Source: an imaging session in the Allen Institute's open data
# Faint or fast: contrast, speed and context in the visual cortex of a mouse that never ran

One neuron in this mouse's primary visual cortex answered a faint grating that drifted slowly across the screen. As the contrast rose, the cell fell almost silent. When the same high-contrast grating sped up, the cell came back, still preferring the same direction of motion. Eighteen others among the 444 recorded cells did the same.

These cells were a minority. A strong, slow grating is the textbook way to drive visual cortex, and many cells here favoured it. Yet it also appeared to hold down many others. The response to it depended on the other gratings shown in the same block, and on movements of the mouse far too small to call running.

## The circuit and the experiment

Layer 2/3 of the primary visual cortex receives input from layer 4, reworks it through local excitation and inhibition, and sends the result to other cortical areas. Its excitatory neurons, marked by the gene Cux2, carried the calcium indicator GCaMP6f in this 102-day-old female. Six planes were imaged, 180 to 280 µm deep and 400 µm across. The planes were only 20 µm apart, so some neurons appeared more than once. Merging these reduced 521 cell bodies to 444 cells.

The mouse was head-fixed on a wheel, with no task and no reward. For about an hour she watched 2-second gratings (25° per cycle) drifting in eight directions, separated by 1 second of grey. Occasional blank trials stayed grey. In contrast blocks, every grating drifted at 1 cycle per second (1 Hz), at 5 to 80% contrast. In speed blocks, every grating had 80% contrast and drifted at 1 to 15 Hz. The two kinds of 14-minute block alternated twice, with six minutes of grey in the middle. One grating, 80% at 1 Hz, belonged to both. It is called the strong, slow grating below.

The stimulus affected 84% of cells detectably. In 249 cells (56%), here called well tuned, it explained at least a tenth of the trial-to-trial variance. Such cells made up 46% of the upper three planes and 63% of the lower three. Below, "signal" means the percentage change in a cell's fluorescence, and "activity" means firing inferred from it.

## 1. Some cells prefer both faint gratings and fast ones

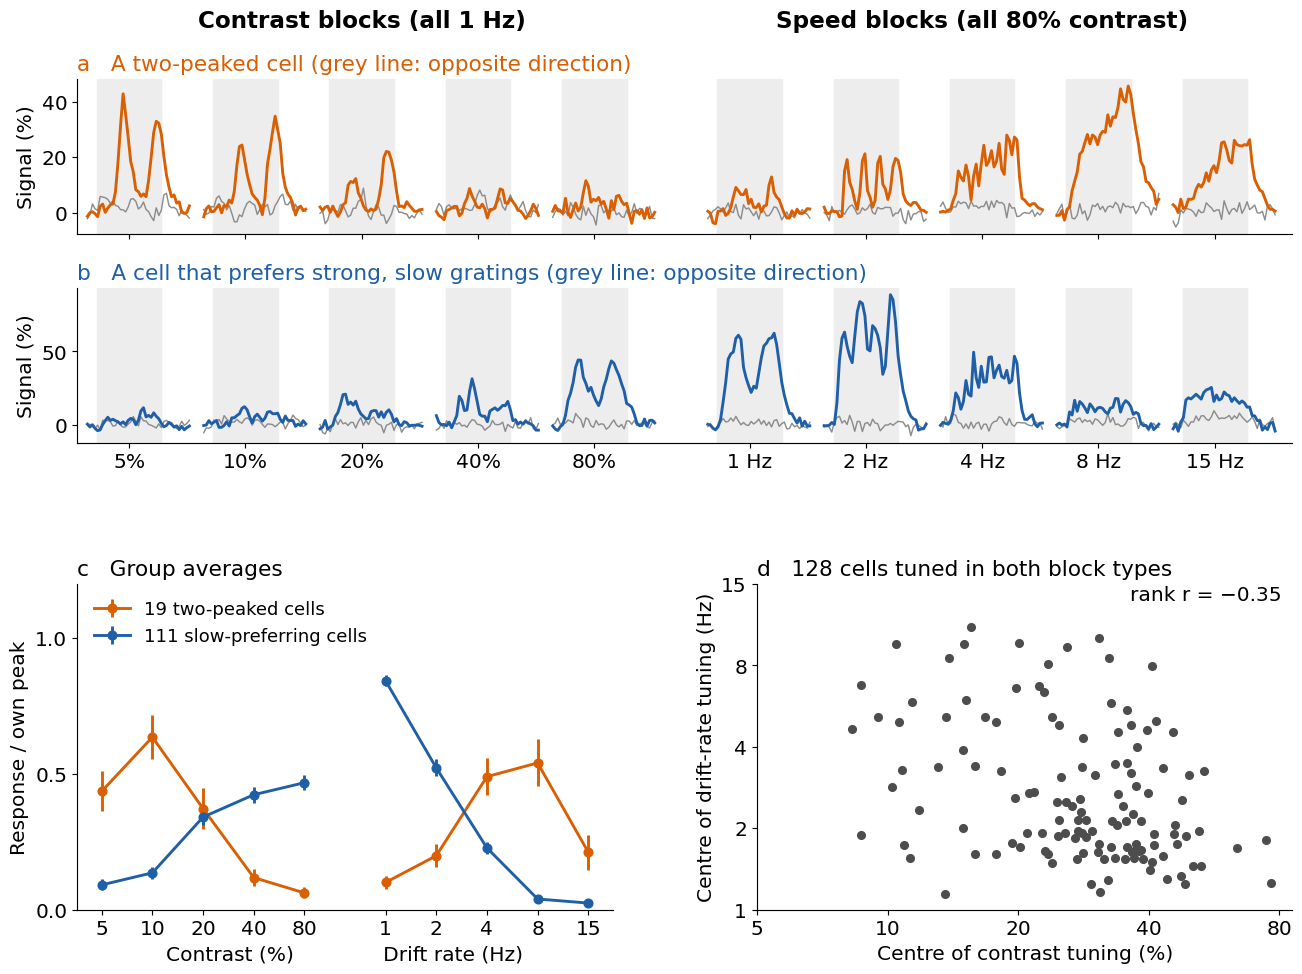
Ninety-two cells responded more to their preferred direction at 4–8 Hz than at 1 Hz. Of these, 19 also responded more to that direction at 5–10% contrast than at 80%. Only 3 of 111 slow-preferring cells did so. In the 19 two-peaked cells, the median signal was 10% for a slow grating of 10% contrast. It fell below 1% when the contrast reached 80%, and recovered to 7% when that strong grating drifted at 4 Hz (panels a and c; shading marks the grating).

The shape was repeatable. Of 18 cells that looked two-peaked in the first half of the session, 13 did so again in the second; in the reverse order, 16 of 25 did. Two neighbours blurred into one cell are an unlikely explanation, because the two peaks shared a direction. For any other direction, an average of only two of the 92 cells showed the faint peak.

The wider population leaned weakly the same way. Among 128 cells well tuned in both kinds of block, those preferring lower contrast preferred faster drift (rank correlation −0.35, p < 0.0001; panel d). The relation held in each half of the session and when the mouse was still, but fell to about −0.2 without the two-peaked cells. The pattern of cells recruited by an 8 Hz grating resembled that for a slow 10% grating (similarity 0.42, where 1 is identical) more than that for the strong, slow grating of equal contrast (0.23).

Faint and fast were far from interchangeable. Most fast-preferring cells lacked a faint peak, and cells preferring 15 Hz favoured middle contrasts.

A probable explanation is that the two-peaked cells receive sensitive, direction-selective excitation over a broad range of speeds, together with inhibition that is greatest for strong, slow patterns. Fading the grating or speeding it up would then release them. In anaesthetised mice, preferred drift rate rises with contrast, and fast gratings appear to recruit less of the pooled suppression called normalisation (Camillo and colleagues, 2020). The two peaks could therefore be two cuts through a single ridge of tuning. Faint, fast gratings would test this, but none were shown.

## 2. The layer's response to a strong, slow grating fades quickly

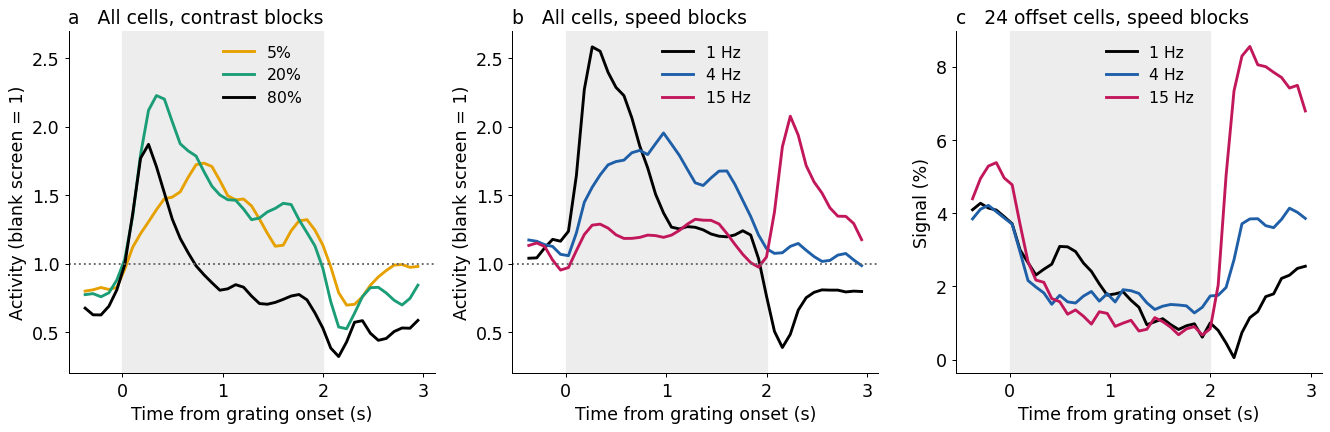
Total activity did not grow with contrast. Relative to blank trials, it was 1.4 at 5% contrast, 1.6 at 20% and only 1.0 at 80%. Both contrast blocks gave this result, as did the trials without movement. Of 151 cells well tuned in these blocks, 65 (43%) peaked at 20% contrast or less.

The loss developed during the grating (panel a). At 80% contrast, activity was 1.65 times the blank level over the first 0.6 s. It sank to 0.70 in the second half of the grating and to 0.45 in the grey gap afterwards. Faint gratings acted more slowly. Cells preferring 5% contrast took a median 0.77 s to reach half their peak, against 0.30 s for cells preferring 80%.

In the speed blocks the response to the same grating also faded, but from a higher peak, and fell below blank only as the grating ended (panel b). There it averaged 1.6 times blank, as much as for any faster grating. Cells preferring 1 Hz kept only 52% of their early activity into the second half of the grating. Cells preferring faster gratings kept 91–98%.

Even in the contrast blocks, the quieting was not universal. Large calcium transients were as common at 80% contrast as at 5%, and about twice as common as on blank trials. The strong grating thus seems to remove widespread weak activity while a few cells fire hard. The blank level rests on only 14 trials and is not true rest: the six minutes of grey gave 1.4 times as much activity, about the same as faint gratings.

Low-contrast preference is known in this cell class (Millman and colleagues, 2020). That study also found that somatostatin interneurons, which inhibit excitatory cells, respond at high contrast. VIP interneurons, which inhibit the somatostatin cells, respond at low contrast. Somatostatin inhibition that builds over about a second would fit the time course here, as would depression of excitatory synapses. No interneurons were recorded.

## 3. A small group of cells fires when fast motion stops

The end of a grating had opposite effects at the two extremes of speed (panel b above). In the following gap, population activity was 0.66 of the blank level after 1 Hz and 1.36 after 15 Hz. For the 15 Hz grating, the population's highest peak came after the grating had gone.

Twenty-four cells (5%), spread over all six depths, had a clear offset response to 15 Hz (panel c). Eleven cells responded to the end of 8 Hz gratings, no more than four to the end of any slower grating, and none to the end of a blank trial. The 24 cells' signal rose by 7%, while the tissue around cell bodies typically rose by 1%. The response was about the same whether the mouse moved or not. Of 18 offset cells picked in the first speed block, 16 responded again in the second.

This does not look like a motion aftereffect, in which cells tuned to the opposite direction would rebound. In 22 of the 24 cells, the response did not depend detectably on which way the grating had moved. The offset cells did favour faint over strong gratings more than other cells did (p < 0.001).

Strong gratings of any speed lowered these cells' signal. One guess is that inhibition from rapid flicker ends promptly, whereas the suppression left by a slow grating lingers. The rebound could also be inherited from the retina or thalamus.

## 4. The same grating is stronger in fast company

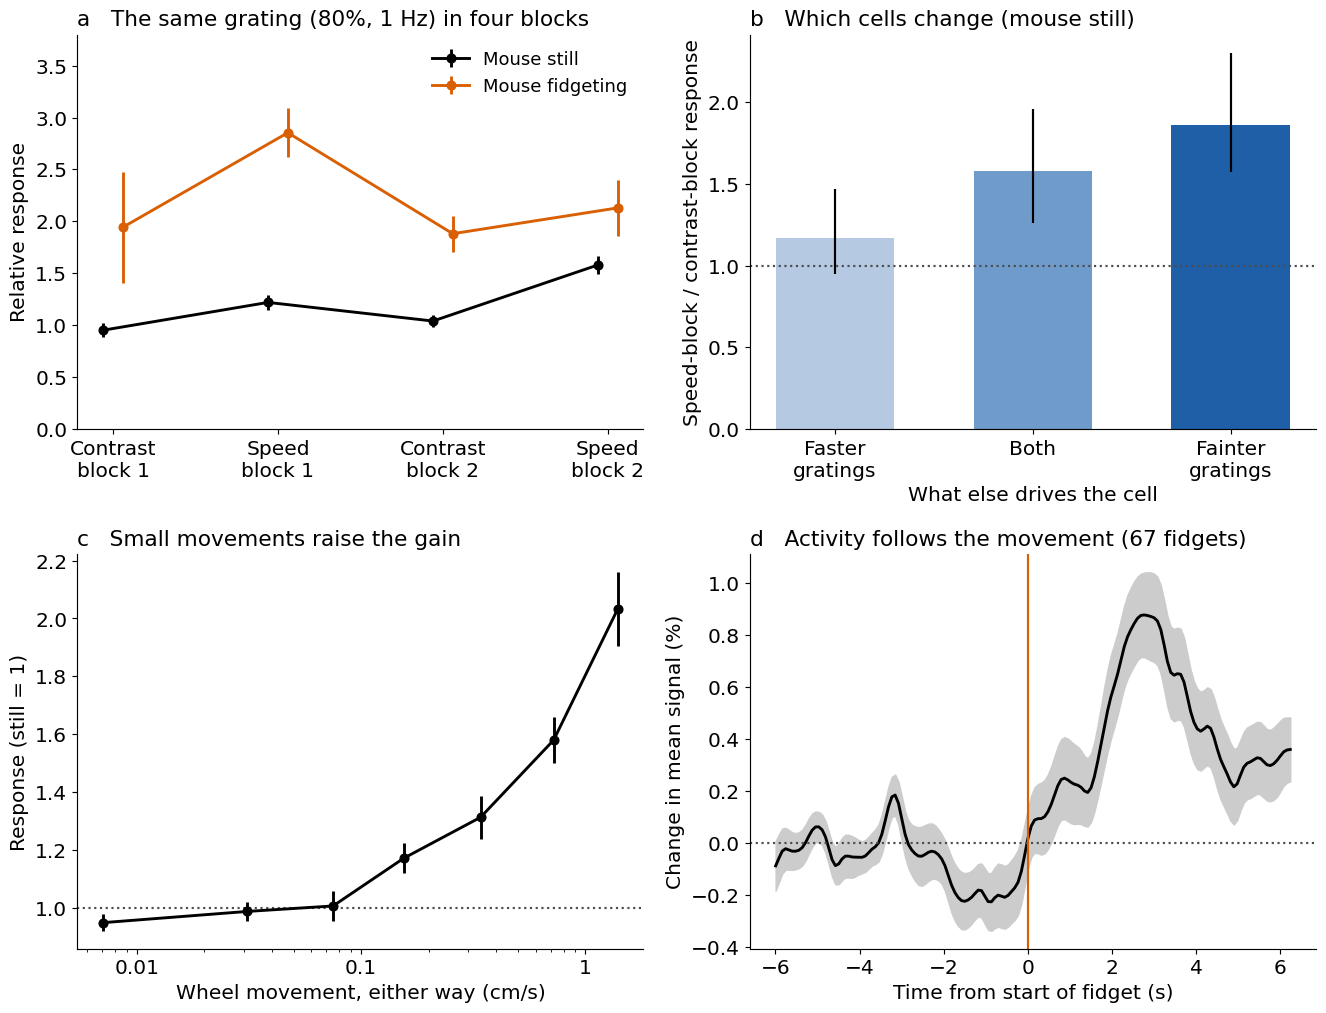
The strong, slow grating was physically identical in the two kinds of block. Yet in 204 cells responsive to similar gratings, it evoked a response 1.48 times larger in the speed blocks (95% interval 1.30–1.68). The response rose, fell and rose again across the four blocks (panel a), which a steady drift in the recording cannot explain. Largely the same cells responded in both settings (pattern similarity 0.92).

Arousal is a serious rival, because the mouse moved on 24% of speed-block trials and 12% of contrast-block trials, and pupil size was not available. However, the ratio was still 1.43 on still trials and 1.37 on the very stillest. The effect also picked out particular cells (panel b). In the third of cells driven most by the fainter slow gratings, the ratio on still trials was 1.86. In the third driven most by faster gratings it was 1.17, not clearly different from 1. Movement, by comparison, boosted both groups about equally, by 2.0 and 1.9 times.

Adaptation to contrast could contribute. A block of strong gratings may make each act like a fainter one, and the most affected cells responded about as they otherwise did to 20–40% contrast. It is unlikely to be the whole story, because across cells the response exceeded that to any contrast in the contrast blocks.

Each cell probably also adapts to the stimuli that actually drive it. A contrast block is an unbroken diet of 1 Hz motion, and even modest contrasts work the sensitive cells hard. A speed block gives them a rest. In anaesthetised mice, cortical adaptation is strongest when the adapting and test gratings match in spatial and temporal frequency (LeDue and colleagues, 2013). Here, a slow grating in the same direction on the preceding trial caused no clear depression, though such pairs were few. Any adaptation probably accumulates over many trials.

## 5. Responses grow during fidgets, and the cells give no clear warning of them

The mouse advanced only about two metres in the hour. On 18% of trials she rocked the wheel back and forth, at a median 0.7 cm/s and with almost no net travel.

During these fidgets the responses of tuned cells were 1.64 times larger. Pairing the movements with the wrong trials never gave more than 1.19. The gain grew with the size of the movement and reached twofold above 1 cm/s (panel c). It was 2.3-fold for gratings of 5–10% contrast and 1.4-fold for gratings of 8–15 Hz, although the indicator may exaggerate gains in weak responses.

Shaking of the image is an unlikely cause, because the added signal followed each cell's tuning. The response to the preferred direction rose from 8% to 15%, while the signal for perpendicular directions went only from 0.8% to 1.2%. Across the session, 238 cells brightened with movement, partly along with the surrounding tissue, and few dimmed.

The cells followed the movement rather than leading it (panel d). Across 67 fidgets that began from rest, the mean signal did not rise in the preceding second, and it peaked 2.8 s after the start. The population pattern just before a fidget could be told from earlier rest on only 52% of occasions, where chance is 50%. One to two seconds after the start, it could be told apart on 78%.

Running is well known to enhance responses in this area, especially to low contrast in layer 2/3 (Millman and colleagues, 2020). This mouse obtained a large gain without going anywhere. The fidgets probably mark bursts of arousal, acting through acetylcholine, noradrenaline or local interneurons. Release from inhibition by VIP cells is one candidate, though that model alone fails to explain the effects of running during visual stimulation (Dipoppa and colleagues, 2018).

## 6. A handful of cells is enough to name the direction

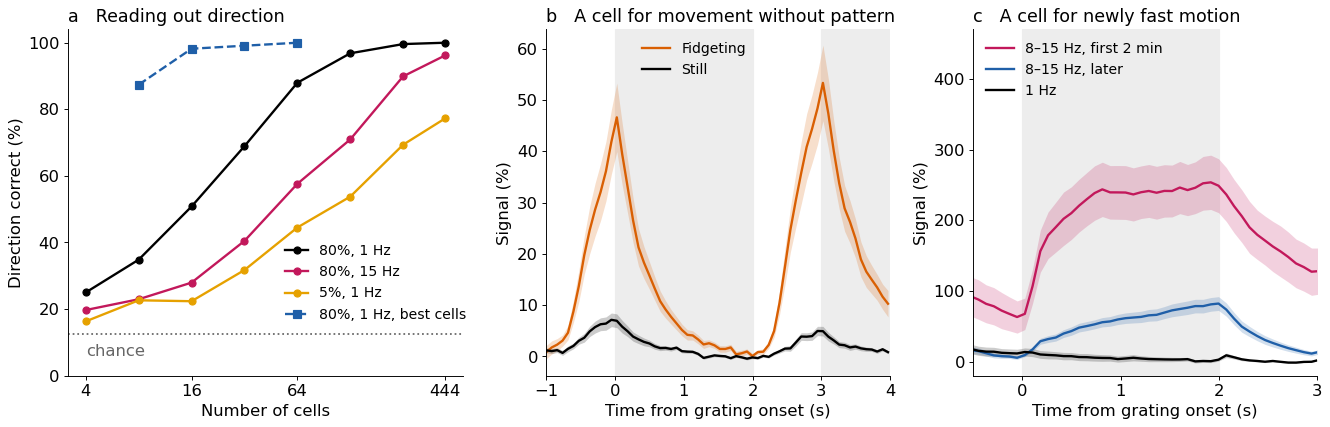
The code for direction was sparse and sharp. A strong, slow grating reliably and selectively recruited about 20 of the 444 cells, and a 5% grating about 8. Roughly four in five well-tuned cells responded at least three times more to their preferred direction than to its opposite, on trials not used to find that preference. Direction also stayed fixed when other things changed: 91% of cells well tuned in both kinds of block chose the same one of the eight directions in each. Near neighbours shared a preference no more often than chance.

For the strong, slow grating, 16 randomly chosen cells identified the direction on 51% of unseen trials, against 12.5% by chance. Sixty-four cells reached 88% and 128 reached 97% (panel a). Just eight well-chosen cells, one per direction, reached 87%, and sixteen reached 98%.

The whole population was virtually always right for that grating, even though its total activity in the contrast blocks was no higher than on blank trials. It was right on 96% of trials at 15 Hz and on 77% at 5% contrast. The information lies in which cells fire. The spike threshold and broad inhibition probably produce this sharpness, and the indicator's insensitivity to single spikes probably exaggerates it.

Movement was harder to read. Given one fidgeting trial and one still trial, eight random cells picked the fidget 59% of the time, 32 cells 70% and all cells 85%. Here too a few cells sufficed: eight well-chosen ones reached 78%, and sixteen did about as well as the whole population.

## 7. Two unusual cells

The cell most closely tied to movement lay 180 µm deep and had almost no grating tuning. It fired when the mouse moved and the screen was empty (panel b). On fidgeting trials its signal averaged 40% late in the grey gap, then collapsed to 2% during gratings of 40–80% contrast. When the mouse was still, the gap produced only 4%. During the six minutes of grey, it averaged 73% with movement and 9% without, so it needed no disappearing grating to trigger it. This cell behaves as if arousal excites it and any strong pattern vetoes it. That resembles the known behaviour of VIP interneurons, although its genetic label marks it as excitatory.

A second cell, 260 µm deep, responded enormously early in both speed blocks (panel c). In their first two minutes, 8–15 Hz gratings gave it a mean signal of 230%, against 60% later. Its plateaus could outlast a grating by seconds and spill into the next, but trials that began with the cell quiet still differed threefold. Very large responses did recur later, on about one fast trial in nine, compared with over half early on. Fifty-eight other fast-preferring cells showed no such decline on average (22% both early and late). Slowly recovering adaptation, or long dendritic calcium events, might explain it. Both cells were singled out after the fact, and they are examples rather than cell types.

## What this session suggests

In this one mouse, a layer 2/3 cell's preferred direction was stable, while the strength of its response depended heavily on contrast, speed, recent stimuli and small movements. One suppressive influence, strongest for slow, high-contrast patterns, could account for both the two-peaked cells and the fading of the layer's response. That link is a hypothesis. It predicts that somatostatin interneurons here favour strong, slow gratings, and that silencing them would fill the trough between the two peaks.

